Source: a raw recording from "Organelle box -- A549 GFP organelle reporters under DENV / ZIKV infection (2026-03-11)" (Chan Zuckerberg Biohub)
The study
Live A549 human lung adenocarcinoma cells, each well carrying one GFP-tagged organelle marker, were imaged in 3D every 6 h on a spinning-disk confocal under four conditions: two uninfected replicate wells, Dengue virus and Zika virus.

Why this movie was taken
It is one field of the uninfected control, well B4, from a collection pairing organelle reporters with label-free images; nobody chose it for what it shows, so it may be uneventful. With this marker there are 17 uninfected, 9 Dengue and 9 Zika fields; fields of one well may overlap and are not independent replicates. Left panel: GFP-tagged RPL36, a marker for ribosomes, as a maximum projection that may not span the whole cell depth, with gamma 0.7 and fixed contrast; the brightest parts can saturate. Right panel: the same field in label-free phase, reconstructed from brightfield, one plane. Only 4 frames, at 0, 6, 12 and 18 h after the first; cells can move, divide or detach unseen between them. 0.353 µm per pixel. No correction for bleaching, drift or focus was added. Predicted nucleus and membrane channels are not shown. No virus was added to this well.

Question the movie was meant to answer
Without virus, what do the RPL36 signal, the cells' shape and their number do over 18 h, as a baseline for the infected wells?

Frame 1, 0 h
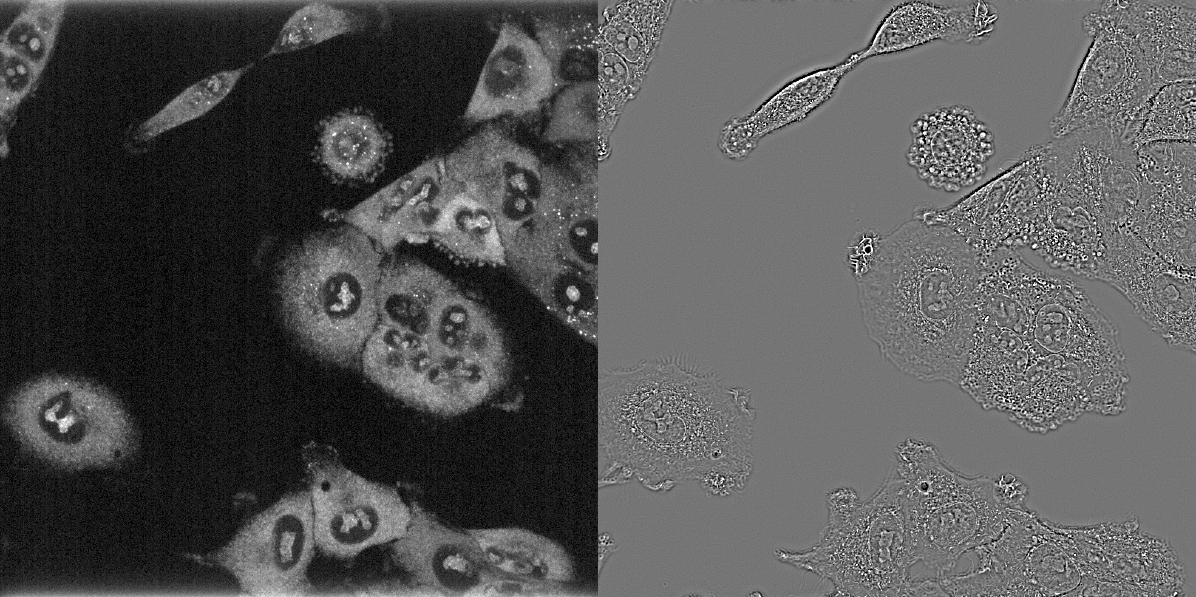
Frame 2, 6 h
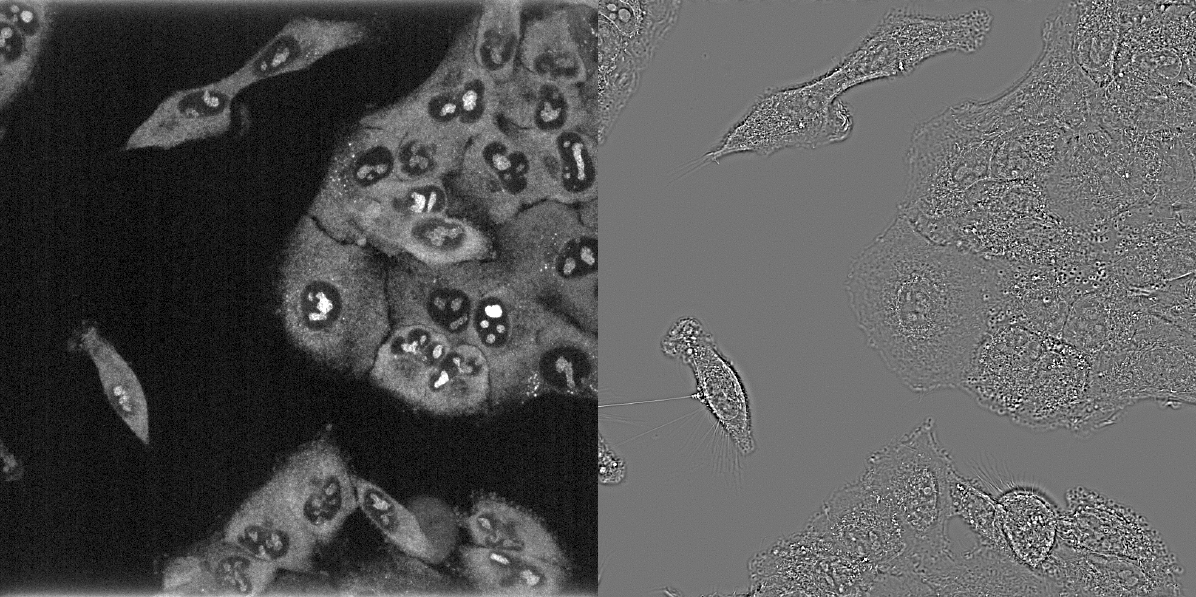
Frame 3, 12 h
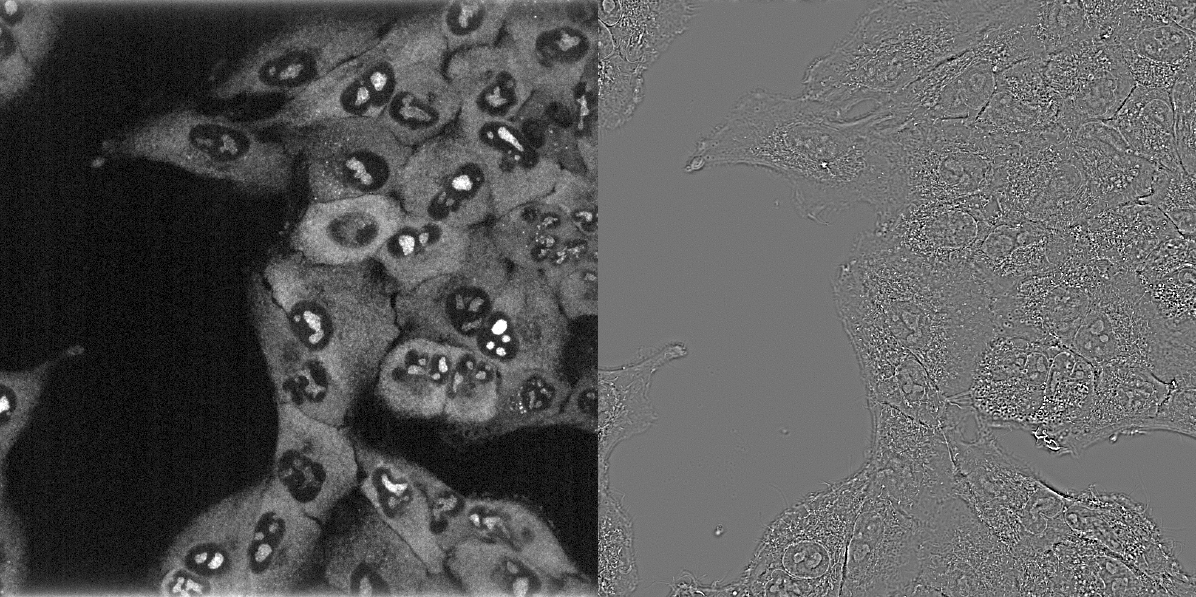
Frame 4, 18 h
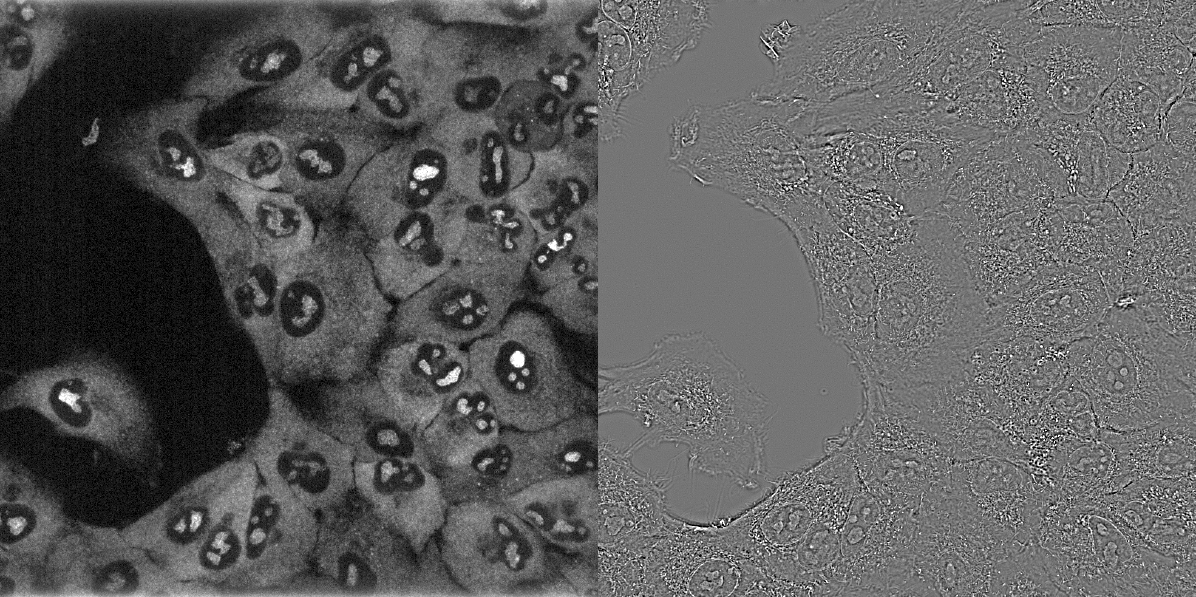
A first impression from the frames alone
Mirror-like pair of multilobed cells separates slowly while its nucleolar bodies become fewer, larger and brighter. Seen: at 0 h two groups of small nuclei or lobes lie in one apparently continuous cytoplasm and hold many dim RPL36 bodies. A curved border is visible by 6 h and a cleft by 12 h. By 18 h there are two distinct cells, each with a few lobes and compact, brighter bodies. Known: after mitosis, prenucleolar material gathers into several nucleoli that can fuse. Inference: these may be sisters of a faulty mitosis, caught soon after division, rebuilding nucleoli in fragmented nuclei. If so, the time to consolidate is long and both sisters share the defect. Flattening, focus and projection could also make bodies seem fewer and brighter.

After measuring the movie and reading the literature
Probable sister cells with lobed nuclei brighten nucleoli
One pair of touching uninfected lung cancer cells with lobed nuclei became visibly separate over 18 hours while their nucleoli brightened about twofold, within the range of 11 single nuclei tracked for comparison, and similar pairs in three of five other movies point to recent cell division.

Tests that could not be run come first: the pair's division was not filmed, no DNA, lamin or membrane channel is available, and lobes cannot be counted in 3D. Whether the lobes come from a faulty mitosis is untested.

What is seen is one pair (n = 1). Two groups of nuclear lobes with RPL36 bodies can be followed through all four frames; the cells share bright cytoplasm, coarse granules and polarity. A notch appears by eye at 6 h, a cleft at 12 h and two cells at 18 h. A dark-line score gives 0.85 at 0 h, but later values (0.67, 0.68) overlap with borderless interiors (0.63-0.79), so it does not time the border. Overlap in the maximum projection could hide a membrane at 0 h.

Both cells' bodies brighten about twofold relative to cytoplasm, mostly by 6 h. Counts disagree: 16 to 6, 16 to 15 or 11 to 10. Projection, focus and flattening could produce apparent changes in number and brightness.

Controls cut both ways. Within the field, two neighbours rise steeply by 6 h, a third hardly does, and one loses its gain by 18 h. Eight nuclei tracked in four other movies all rise by 18 h, 1.2- to 3.7-fold. The pair's 18 h gain is therefore unremarkable (3 of 11 controls exceed it), but its early rise is matched by only 2 of 11.

Similar pairs occur in 3 of 5 other movies. In an uninfected well, a round cell is replaced by two lobed cells within 6 h. In a Zika-well field, a cell with one compact nucleus at 6 h is replaced by a lobed pair with bright bodies at 12 h, apart at 18 h. A Dengue-well field shows a third pair. No channel shows which cells are infected. By eye, two other apparent divisions gave oval daughters, so lobing is not universal.

I conclude that these are probably recently divided sisters rebuilding nucleoli (75%), with flattening adding to the brightening. A faulty mitosis is plausible (35%) but untested. Unusually slow consolidation is not supported: there is no start time, and in the Zika-well field and in one uninfected daughter bright bodies are present in lobed cells within one 6 h interval. The nearest paper, PMC6879204, already shows nucleolar number falling and area rising beyond 3 h after mitosis in HeLa. What remains is one more probable example, in lobed cells, without a robust fall in number. The record has no paper and does not mention it.

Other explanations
1) Faulty (for example multipolar or missegregating) mitosis as the cause of the lobes; a subtype of the best explanation, about 35%. For: several lobes in both cells; by eye, other apparent divisions give oval daughters (bright cell in uninfected1_7; speckled pair in DENV_5). Against: no DNA or lamin marker, no mitosis seen, lobed nuclei common.
2) Flattening, focus or projection produces much of the brightening; compatible with the best explanation, about 45%. For: all 11 control nuclei rise by 18 h; field medians rise 0-18 h in 6 of 6 movies (3-19 nuclei per frame); cytoplasm falls 0.255 to 0.219. Against: 9 of 11 controls lack the steep 6 h rise.
3) One binucleate cell with delayed abscission, about 8%. For: no border detected at 0 h. Against: notch by 6 h; overlap can hide a border.
4) Unrelated lobed neighbours, about 12%. For: lobing is common. Against: shared texture, brightness and polarity.

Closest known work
Nearest: PMC6879204 (opened). HeLa nucleoli at 1.5 h and 3 h after mitosis and at G2/M: number falls, mean area rises, continuing past 3 h; coalescence takes hours. Same: direction and hours-long scale. Differs: HeLa, NPM marker, 3D stacks, not lobed sister pairs. Left as new: only that one probable lobed sister pair brightens similarly, with no robust fall in number.
PMC8613291 (opened): model in which chromatin slows nucleolar coalescence. Differs: simulation of normal nuclei.
PMC10308086 (opened): says nuclei are rounded just after mitosis and deform later. Differs: no lobed daughters; gives no support for lobed newborn nuclei being normal.
PMC7289584 (abstract only): defects in envelope reformation and segregation give aberrant nuclei. Differs: no nucleolar time course.
PMC11670937 (abstract only): nuclear and nucleolar abnormalities in cisplatin-treated HeLa. Differs: drug treatment, fixed staining.

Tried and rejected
First nuclear polygons included cytoplasm; replaced by tighter hulls. U1 was left out of a check and is added with the same metric; it weakens the earlier statement that neighbours brighten as much. Line-profile dips overlapped their nulls, whose boxes included nuclei or background, and were not used. The oriented score detects known borders but its nulls overlap too. The three body counts disagree. The uninfected2_7 crop was a copied position, not evidence of absence. The eight tracked nuclei use a fixed circle and ring, which can include granules or background. Bleaching is not the cause, since nucleolar signal rises while cytoplasm falls. Saturation affects U2 and the right cell at 6 h, so those ratios are lower bounds.

